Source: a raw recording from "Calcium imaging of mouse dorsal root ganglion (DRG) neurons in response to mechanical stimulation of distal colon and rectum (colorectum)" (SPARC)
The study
The authors image dorsal root ganglia (DRG) still connected to the colorectum ex vivo, to characterize how colorectal afferents respond to mechanical and chemical stimuli and where their cell bodies lie.

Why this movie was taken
It is one of many recordings across ganglia, mice and stimuli; nobody chose it for what it shows. It films the L5 DRG of a male mouse (17.2 weeks, saline group). VGLUT2 sensory neurons express GCaMP6f, brighter when calcium rises. The stimulus, read from the file name, is probably graded colorectal distension (15 to 60 mmHg); onset times are not recorded. Only a small share of a ganglion's neurons serve the colon. Top panel: widefield fluorescence, reduced in size. Bottom panel: the same field, aligned, showing each spot's rise over its baseline relative to its surroundings (black none, white 4%), lightly smoothed in space and time. It hides changes shared by the whole field; focus shifts, movement or drifting debris can light it up, and rings or crescents during tissue shifts are probably dust. 175 frames, one in 12 of 2100, cover about 35 s (timed from this mouse's other recordings), so brief events can be missed. Scale not recorded.

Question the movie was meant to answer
Do any neurons in this ganglion change their calcium signal during the recording, and if so, which, when and for how long?

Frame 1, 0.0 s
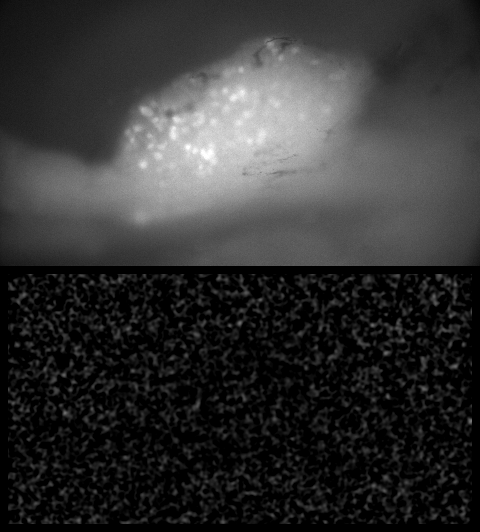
The L5 dorsal root ganglion holds the cell bodies of sensory neurons whose axons run out to peripheral targets and centrally to the spinal cord. VGLUT2 marks glutamatergic neurons, and here those cells carry GCaMP6f. When stretch of the colorectal wall opens mechanosensitive channels in an afferent ending, spikes travel toward the cord and can invade the soma, where voltage-gated channels admit calcium. GCaMP6f then brightens within a fraction of a second and fades more slowly, so a train of spikes should appear as a sustained rise in one round soma. The recording probably probes this with graded distension, and since few L5 neurons supply the colon, I would expect isolated responders rather than a whole-ganglion response.

At the start, the ganglion looks quiet. Dozens of somata stand out, most densely toward one end and along one flank, but resting brightness reflects indicator amount, depth and focus as well as calcium, so the brightest cells need not be active. Neurons deeper in the tissue probably add to the diffuse glow. The rise-over-baseline map shows only fine speckle, equally present outside the ganglion, and no soma-shaped spot; a faint short streak within the ganglion is too weak and elongated to call a neuron responding.

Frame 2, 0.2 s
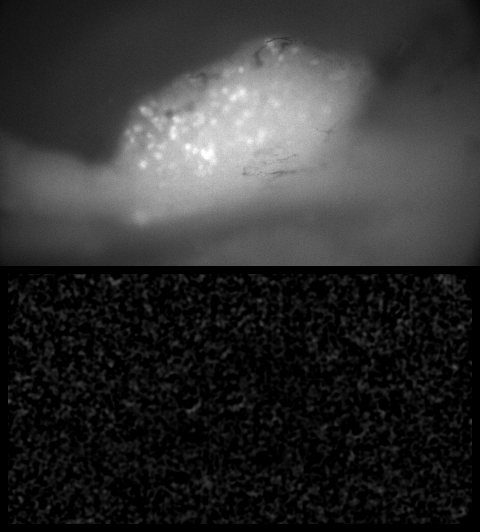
The ganglion's neurons stay at rest over this fifth of a second, with no soma showing a calcium rise that stands clear of the background. The same somata keep their brightness and positions, and the rise-over-baseline map has no filled, round spot of cell size. The faint streak noted earlier is now a thin crescent close to the brightest cluster of somata, with a similar faint arc farther along the ganglion. Calcium entering through voltage-gated channels should brighten most of a soma's profile together, whereas these arcs are wider than a cell and follow no soma outline, so they are probably shadows of dust on the optics rather than firing. The speckle is weaker everywhere, outside the ganglion too, so that is not a change in the neurons.

This brief quiet cannot separate colonic afferents that have not yet been stretched from ones that are silent or out of view, since the onset of distension is unknown.

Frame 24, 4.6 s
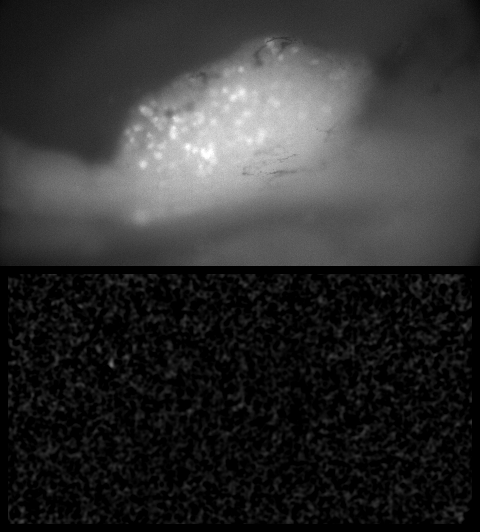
The ganglion's neurons remain quiet through 4.6 s, with no soma filling in as a round calcium rise. The one new signal flares from about 3.2 s and is still present at 4.6 s, long enough to resemble the start of a response to a spike train. However, it lies just beyond the ganglion's edge near the dense group of somata, on a small, faint speck that sits there in the fluorescence image throughout. The speck stays put rather than drifting past, so slight jitter of something lodged beside the ganglion is likelier than a neuron loading calcium.

The arcs beside the brightest cluster persist without ever filling a soma. At about 4.5 s the whole ganglion makes a first small jump, and other recordings of this ganglion, under distension and under shear, begin to move at almost the same time. Stimulation of the colorectum therefore probably starts here, which would make the preceding quiet a true resting period. Very brief transients could still fall between the sampled frames.

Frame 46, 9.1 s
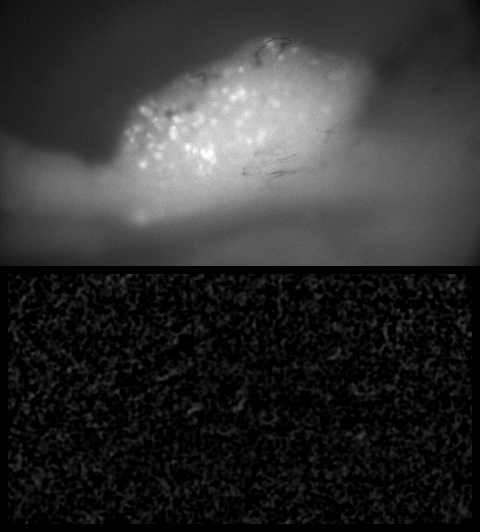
One neuron at the ganglion's lower margin probably fires a short burst, the first sign of activity in the recording. A compact spot emerges there at about 5.4 s, peaks at 5.8 to 6.0 s at roughly 2% over baseline, and has faded by 6.4 s, with a weaker flicker in the same place near 7.6 s. A few spikes that briefly admit calcium into the soma would give this rise and quick clearance. It stands well above the noise and stays in place, but no soma can be made out there yet, so on its own it is a candidate rather than proof. The burst follows the ganglion's jump at about 4.5 s by a second, as expected if a first, low pressure step recruited the cell, though chance timing is possible.

The other neurons stay quiet, and the resting somata keep their brightness. The speck beyond the ganglion's edge dims again by 5.4 s. The faint arcs along the brightest cluster and farther along the ganglion are unchanged through 9.1 s, which fits fixed dust shadows rather than several neurons firing.

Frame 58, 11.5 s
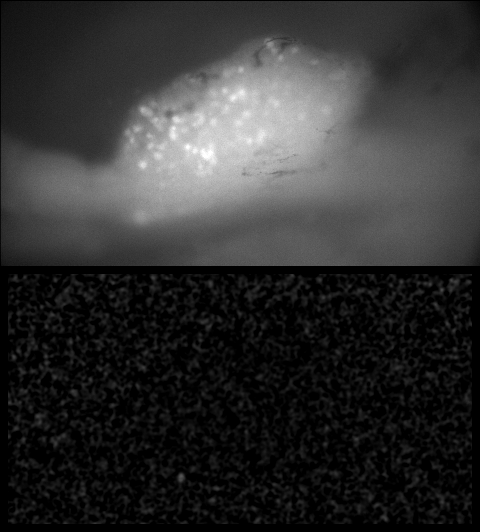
The candidate neuron at the ganglion's lower margin becomes active again. Its calcium signal emerges at about 10.3 s, is clear by 11.1 s and is still raised at 11.5 s, as a small, compact spot at the same place as the brief burst near 6 s. A neuron loading calcium during a few spikes should brighten in place like this, and a recurrence at one spot makes a passing particle unlikely. No distinct soma is visible there at rest, so it is probably a dim or deeper neuron. The ganglion also shifts at about 11 s, probably as a second pressure step stretches the colorectum, yet the cell's rise begins more than half a second earlier. Either the cell fires partly on its own or its first spikes had another cause.

The speck beside the dense somata flares once more at 10.9 to 11.1 s and fades by 11.5 s. It has kept its place since the start, so it is not a cell joining in. The faint arcs along the brightest cluster also fade as the tissue shifts, without any soma filling. Among the resolved somata, no afferent yet shows a response to distension.

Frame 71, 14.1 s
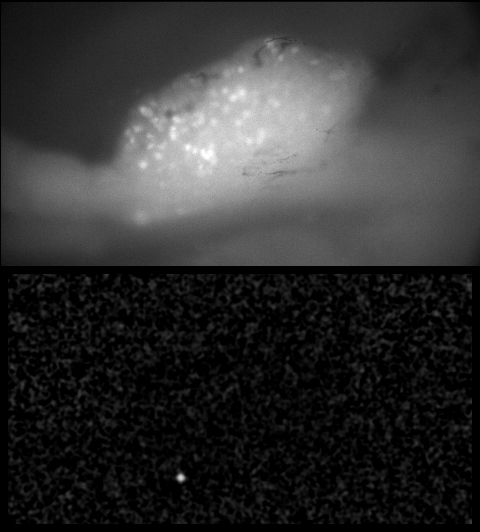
The neuron near the ganglion's lower margin is now almost certainly firing, and much harder than before. Its calcium signal stays raised to about 12.1 s, sags to its lowest at 12.7 s without reaching baseline, climbs steeply from 12.9 to 13.3 s, holds briefly, and is brightest at 14.1 s, about 5% over baseline. A sag and a larger return at the same compact spot fit a few spikes, a lull in which some calcium is cleared, then a stronger or faster burst whose calcium adds up in the soma. A drifting particle should have moved on. Tissue movement is a poor explanation, because the ganglion shifts in its main step before 12.5 s, while the steep rise comes afterwards. A faint round profile is now just discernible there in the ganglion itself, as expected for a dim or deeper cell body.

The other visible neurons remain quiet, so the activity is confined to this cell. The ganglion has been held displaced since about 11.3 s, so the burst falls within a probable pressure step and could be a colonic afferent recruited by it. Spontaneous firing or another input remains possible.

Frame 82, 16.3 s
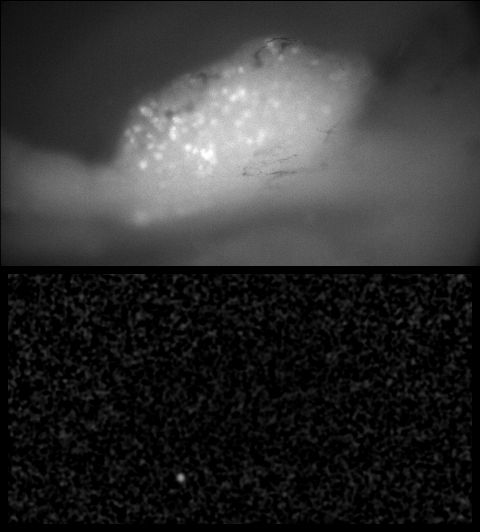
The neuron near the lower margin keeps its calcium raised for most of this interval, then begins to clear it as the tissue is released. Its signal stays near the 14.1 s level, about 5% over baseline, until 15.9 s, falls at 16.1 s and is clearly weaker, though not gone, at 16.3 s. In earlier work on this kind of preparation, the indicator follows single spikes up to about 4 per second and merges faster ones into a raised level [PMC6513768], so this plateau probably reflects continued or rapid spiking. The spot stays fixed, compact and filled throughout, and the faint profile in the ganglion dims with it.

No other soma joins in. The ganglion, held displaced since about 11 s, springs back at 16.0 s. That hold of about 5 s matches the pressure steps used by this group [PMC6513768], and another distension recording of the same ganglion shifts at the same moments, so the pressure was probably released here. The fall in calcium with the release suits a slowly adapting colonic afferent losing its stretch, although a chance end of a spontaneous burst would look alike.

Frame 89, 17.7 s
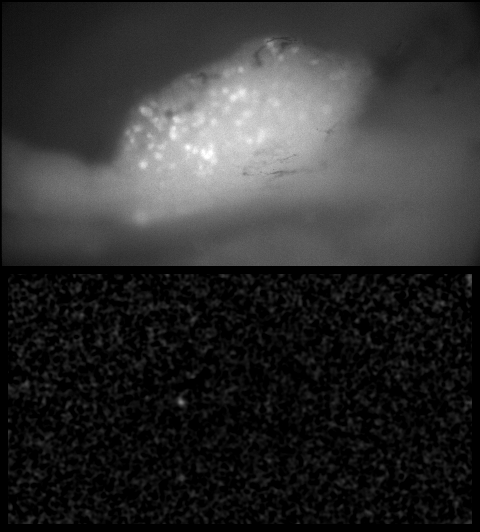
The neuron near the lower margin is winding down its response, while a possible second responder appears among the densely packed somata. The first cell's signal holds at a reduced level through about 16.7 s, eases by 16.9 s and is much weaker by 17.5 to 17.7 s, though the spot can still be made out. This gradual decline suggests that some firing continued after the probable release of pressure, then slowed, letting calcium extrusion and uptake outpace entry. Its strong rise has lasted about 4.5 s since 12.9 s.

The new spot is absent at 17.3 s, present at 17.5 s and slightly brighter at 17.7 s, a rise fast enough for GCaMP6f during a spike burst. It lies within the ganglion, between the dense group and the brightest cluster, and is compact but slightly lopsided. The ganglion jumps again at 17.5 s, probably with a third pressure step. A burst at the onset of stretch would suit a rapidly adapting afferent, but a jump at that same instant, beside a bright soma and on the rim of a dust shadow, could mimic one; a filled spot that persists would favour a neuron.

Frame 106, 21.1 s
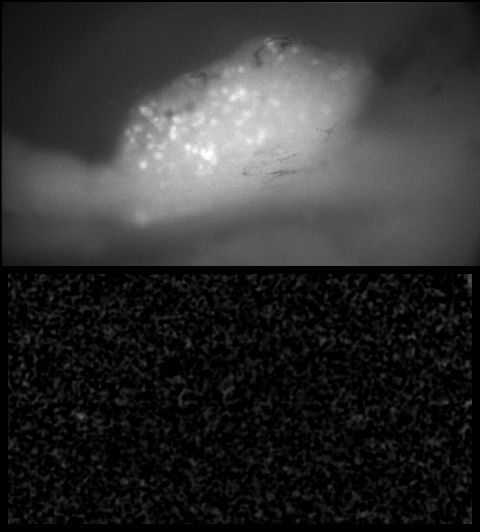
The neuron near the lower margin gives one more weak calcium rise and then falls silent while the tissue is still displaced. Its signal rebounds at the same place at 18.1 to 18.3 s, less than a second after the ganglion jumped at 17.5 s, then sinks into the noise by about 19.5 s and does not return through 21.1 s. A few spikes at the start of a probable third pressure step would explain this, after which the soma clears its calcium over one to two seconds. The ganglion stays displaced to the end of the interval, so if pressure is still being held, the cell either adapts quickly this time or was not driven by it. The strong plateau during the previous step makes a simple pressure response less convincing.

The possible second responder fades to a faint streak by 18.3 s and is hard to separate from open arcs by 18.9 s. These are dust shadows displaced against the shifted tissue, so I hold that responder loosely. A spot beyond the ganglion shifts position between 20.5 and 21.1 s, as drifting debris would and a soma would not. The lower-margin cell remains the only convincing responder.

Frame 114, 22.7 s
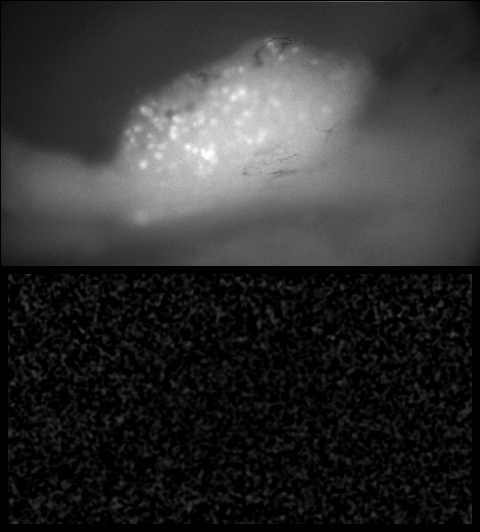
The ganglion's neurons are quiet again through 22.7 s, and the lower-margin cell stays at baseline, with no detectable calcium rise since about 19.5 s. Such a lasting silence suggests that its spike train has ended rather than paused, because the earlier sag near 12.7 s reversed within about half a second. The ganglion stays displaced until 22.5 s, then springs back, about 5 s after its jump at 17.5 s. If that hold marks a pressure step, the cell was silent for most of it, although it had fired throughout much of the previous one. Adaptation or fatigue could explain this, but so could firing that depends little on pressure. Sparse single spikes could still go undetected.

The open arcs among the somata linger to about 22.3 s and sink into the noise as the tissue springs back, without any cell filling in. This fits dust shadows and gives no further support to the possible second responder. The spot beyond the ganglion also disappears, by 21.7 s, as a passing particle would.

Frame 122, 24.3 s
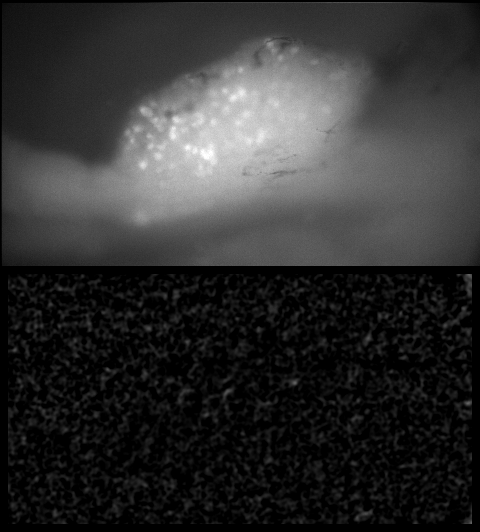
The ganglion's neurons stay quiet through 23.7 s, and the lower-margin cell remains silent, now for nearly 5 s. This further supports an ended spike train rather than a pause like its brief earlier sag, though isolated spikes could still go unseen.

At about 24.0 s the whole ganglion jumps again, as it did at 17.5 s, and the same open arcs reappear. The other distension recording of this ganglion jumps at the same time and the shear recordings do not follow this timetable, so this probably marks the start of a fourth pressure step, the highest if the steps rise as planned. As the ganglion moves, a small, compact spot appears among the dimmer somata away from the dense group, and is clear at 24.3 s. It could be a neuron starting to admit calcium at the onset of a strong stretch. Because it starts with the jump and lies beside a soma, movement at that soma's edge could also produce it, and whether it fades while the tissue stays displaced will help decide.

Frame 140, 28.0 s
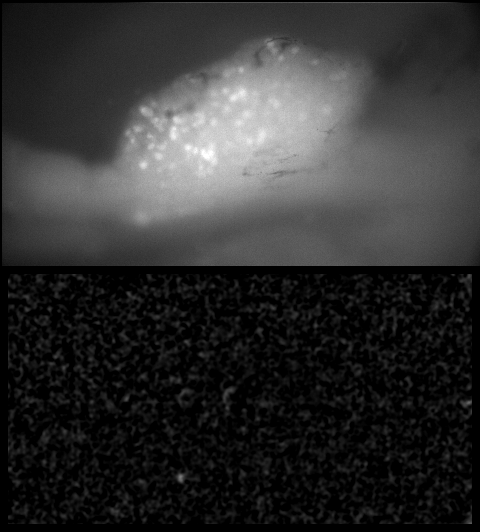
The neuron near the lower margin is firing again after about 5 s of silence. At the same site, a weak calcium rise appears at 24.7 s, less than a second after the ganglion jumped, peaks near 25.3 s and sags by 25.8 s. A second, stronger rise follows from 26.2 s, peaks near 27.6 s and persists at 28.0 s as a compact, fixed spot about 3% over baseline. Renewed spikes would reopen voltage-gated channels and load the soma faster than it clears calcium, and the repeat at one place strongly favours a living cell. The ganglion is held displaced throughout, so a probable fourth pressure step may have recruited the cell, but intermittent spontaneous firing would look the same.

The spot among the dimmer somata stays in place at a steady level until about 25.8 s and fades by 26.8 s, while the ganglion remains displaced and the arcs continue. An edge revealed by movement should have lasted as long as the displacement, so a burst of roughly 2 s in a second neuron, silenced by adaptation, becomes plausible. Its signal is only about 1% over baseline, which leaves it unproven. No other soma fills in.

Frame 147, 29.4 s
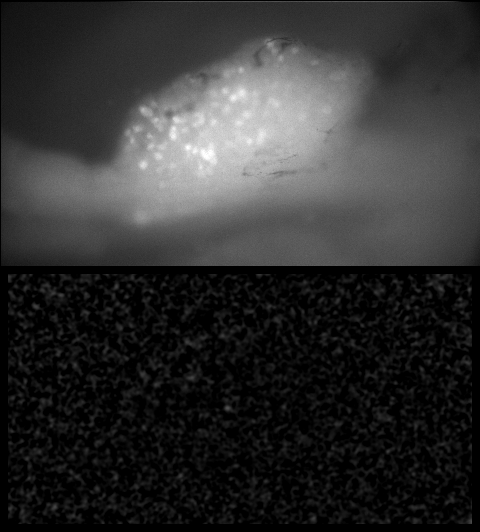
The neuron near the lower margin ends its second strong bout and clears much of its calcium. Its signal is high at 28.2 to 28.4 s, weakens from 28.6 s and is close to the noise in the map by 29.4 s. Spikes probably kept loading the soma until about 28.4 s, then slowed, leaving pumps and mitochondria to lower calcium over roughly a second. The bout has lasted about 3 s since 26.2 s, shorter than the first. The ganglion springs back at about 29.1 s, about 5 s after its last jump, which probably marks release of the fourth pressure step. The calcium was already falling by then, so adaptation or an end to spontaneous firing fits the start of the decline better than loss of stretch.

The movement arcs fade with the release. A weak, compact spot in the dense group shows on and off through 29.2 s and then fades as the tissue returns, so movement may explain it. Another spot beside the brightest cluster has been growing slowly through the interval and stands alone at 29.2 to 29.4 s. It did not vanish when the tissue sprang back, so a slow calcium rise in a second neuron is possible, but it is still weak.

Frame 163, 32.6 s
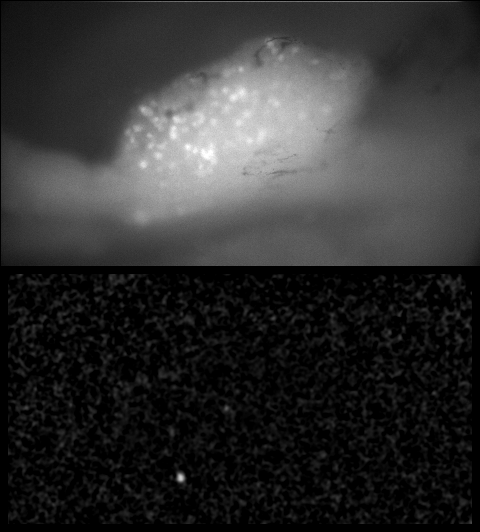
The neuron near the lower margin fires a third strong bout after only about a second of quiet, now that the ganglion has sprung back. Its calcium signal is at the noise at 30.0 s, emerges from 30.2 s, is clear by 30.6 s, peaks near 32.2 s at about 5% over baseline and eases only slightly by 32.6 s. Spikes probably admit calcium faster than pumps and mitochondria remove it for about two seconds, after which entry and clearance come nearly into balance. A faint round profile in the ganglion again matches the filled spot. The ganglion has been almost still since 29.3 s, so tissue movement cannot explain this rise. If the last pressure step was indeed released then, this bout, among the strongest, runs without distension, which points to spontaneous firing, an after-discharge or another input. Colonic contractions are a weaker explanation, because the group's published bath contains nifedipine [PMC6513768].

The weak spot beside the brightest cluster stays in place as a compact profile through 32.6 s. It kept its brightness when the ganglion moved back and the arcs vanished, so it could be a second neuron with slowly raised calcium, though a gradual focus change remains possible. No other soma responds.

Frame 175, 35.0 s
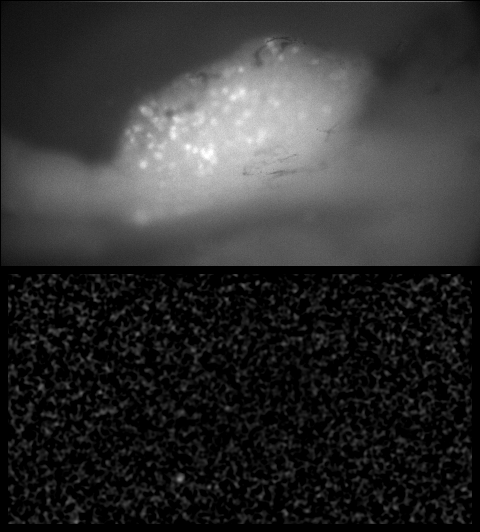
The neuron near the lower margin slowly winds down its third strong bout, but its calcium has not returned to baseline when the recording ends. Its signal stays high through 33.4 s, weakens from 33.8 s to 34.4 s, and lifts slightly before the end, still as a filled spot at 35.0 s. This incomplete decline suggests that spikes tapered off while still admitting some calcium. The ganglion is not displaced again, so a new pressure step is unlikely to drive it. The bout has lasted nearly 5 s.

The weak spot beside the brightest cluster is strongest at about 33.0 to 33.6 s and, though slightly weaker, is still raised at the end. It has brightened slowly since before the ganglion sprang back, which fits a second neuron's low-rate firing better than displacement, but it remains unproven.

Overall, one neuron is convincingly active: briefly near 6 s, from 10.3 to about 19 s with a strong bout from 12.9 s, from 24.7 to 29.4 s, and from 30.2 s onward. Some rises follow the ganglion's probable pressure steps, but others begin before a step or after the last release, so it is a candidate colonic afferent that probably also fires without distension.

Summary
The L5 ganglion holds sensory somata whose peripheral axons can carry spikes from the colorectum. Spikes that invade a soma open voltage-gated channels, and GCaMP6f reports the calcium entry until pumps and mitochondria clear it. The visible neurons were quiet for about 5 s. One neuron at the lower margin, scarcely distinguishable at rest, then gave a brief burst at 5.4 to 6.4 s. It became active again at 10.3 s, fired strongly from 12.9 to about 16 s, and declined, with a rebound at 18.3 s, to baseline by about 20 s. After about 5 s of silence it fired weakly at 24.7 to 25.6 s, more strongly from 26.2 to 29.4 s, and again from 30.2 s until the end. The ganglion was displaced in four probable pressure steps, near 4.5, 11, 17.5 and 24 s, the last three each held about 5 s. Most other somata stayed unchanged.

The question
Yes: one neuron at the lower margin convincingly changes its calcium signal. It is briefly active for about 1 s near 6 s, raised for about 9 s from 10.3 s (strongest 12.9 to 16 s), active for about 5 s from 24.7 s with a dip near 25.8 s, and for nearly 5 s from 30.2 s to the end. Rises reach about 2% in the weak events and 5% in the strongest. The frames at 14.1, 28.0, 32.0 and 35.0 s show it best, because the same filled spot recurs without moving. Three fainter candidates remain: a cell among the dimmer somata at 24.1 to 26 s, a slow rise beside the brightest cluster from about 28 s, and a short flash among the dense somata at 17.5 to 18.3 s, the last easily mimicked by movement. Brief or deep responders could be missed. Distension is not shown to be the responder's cause.

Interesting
1. The responder's firing only partly follows the probable pressure steps. Weak rises follow the first, third and fourth displacements within about a second, and its strong plateau fell as the second was released. Yet it began before the second, was silent through most of the third, and fired one of its strongest bouts after the last release. In a shear-flow recording of the same ganglion, the same cell also fires in irregular bouts, one before the tissue begins to move. Ongoing spontaneous firing, perhaps modulated by stretch, is therefore likely. Pressure recorded alongside calcium, unstimulated control recordings, and silencing the colonic nerve ending would test this.

2. The active cell is dim at rest, while the brightest somata stay silent. Resting brightness may reflect indicator amount, depth or poor calcium control rather than activity. I am confident of the contrast but not the reason. Colonic afferents are rare in L5, 7 of 791 in earlier work [PMC6513768], so retrograde tracing from the colon, confocal imaging and a final high-potassium stimulus would show whether it is one and whether the bright cells can respond.

3. The ganglion itself seems to record the stimulus. Its displacements repeat at the same times in another distension recording of this ganglion, are not seen in the same pattern under shear, and match the published 5 s steps of 15 to 60 mmHg [PMC6513768]. The timing is fairly secure, the pressures are assumed. The spot at 24.1 to 26 s fades while the last displacement is still held, as a high-threshold, adapting afferent might. Repeating that step with the ganglion better anchored would tell a cell from an edge artefact.

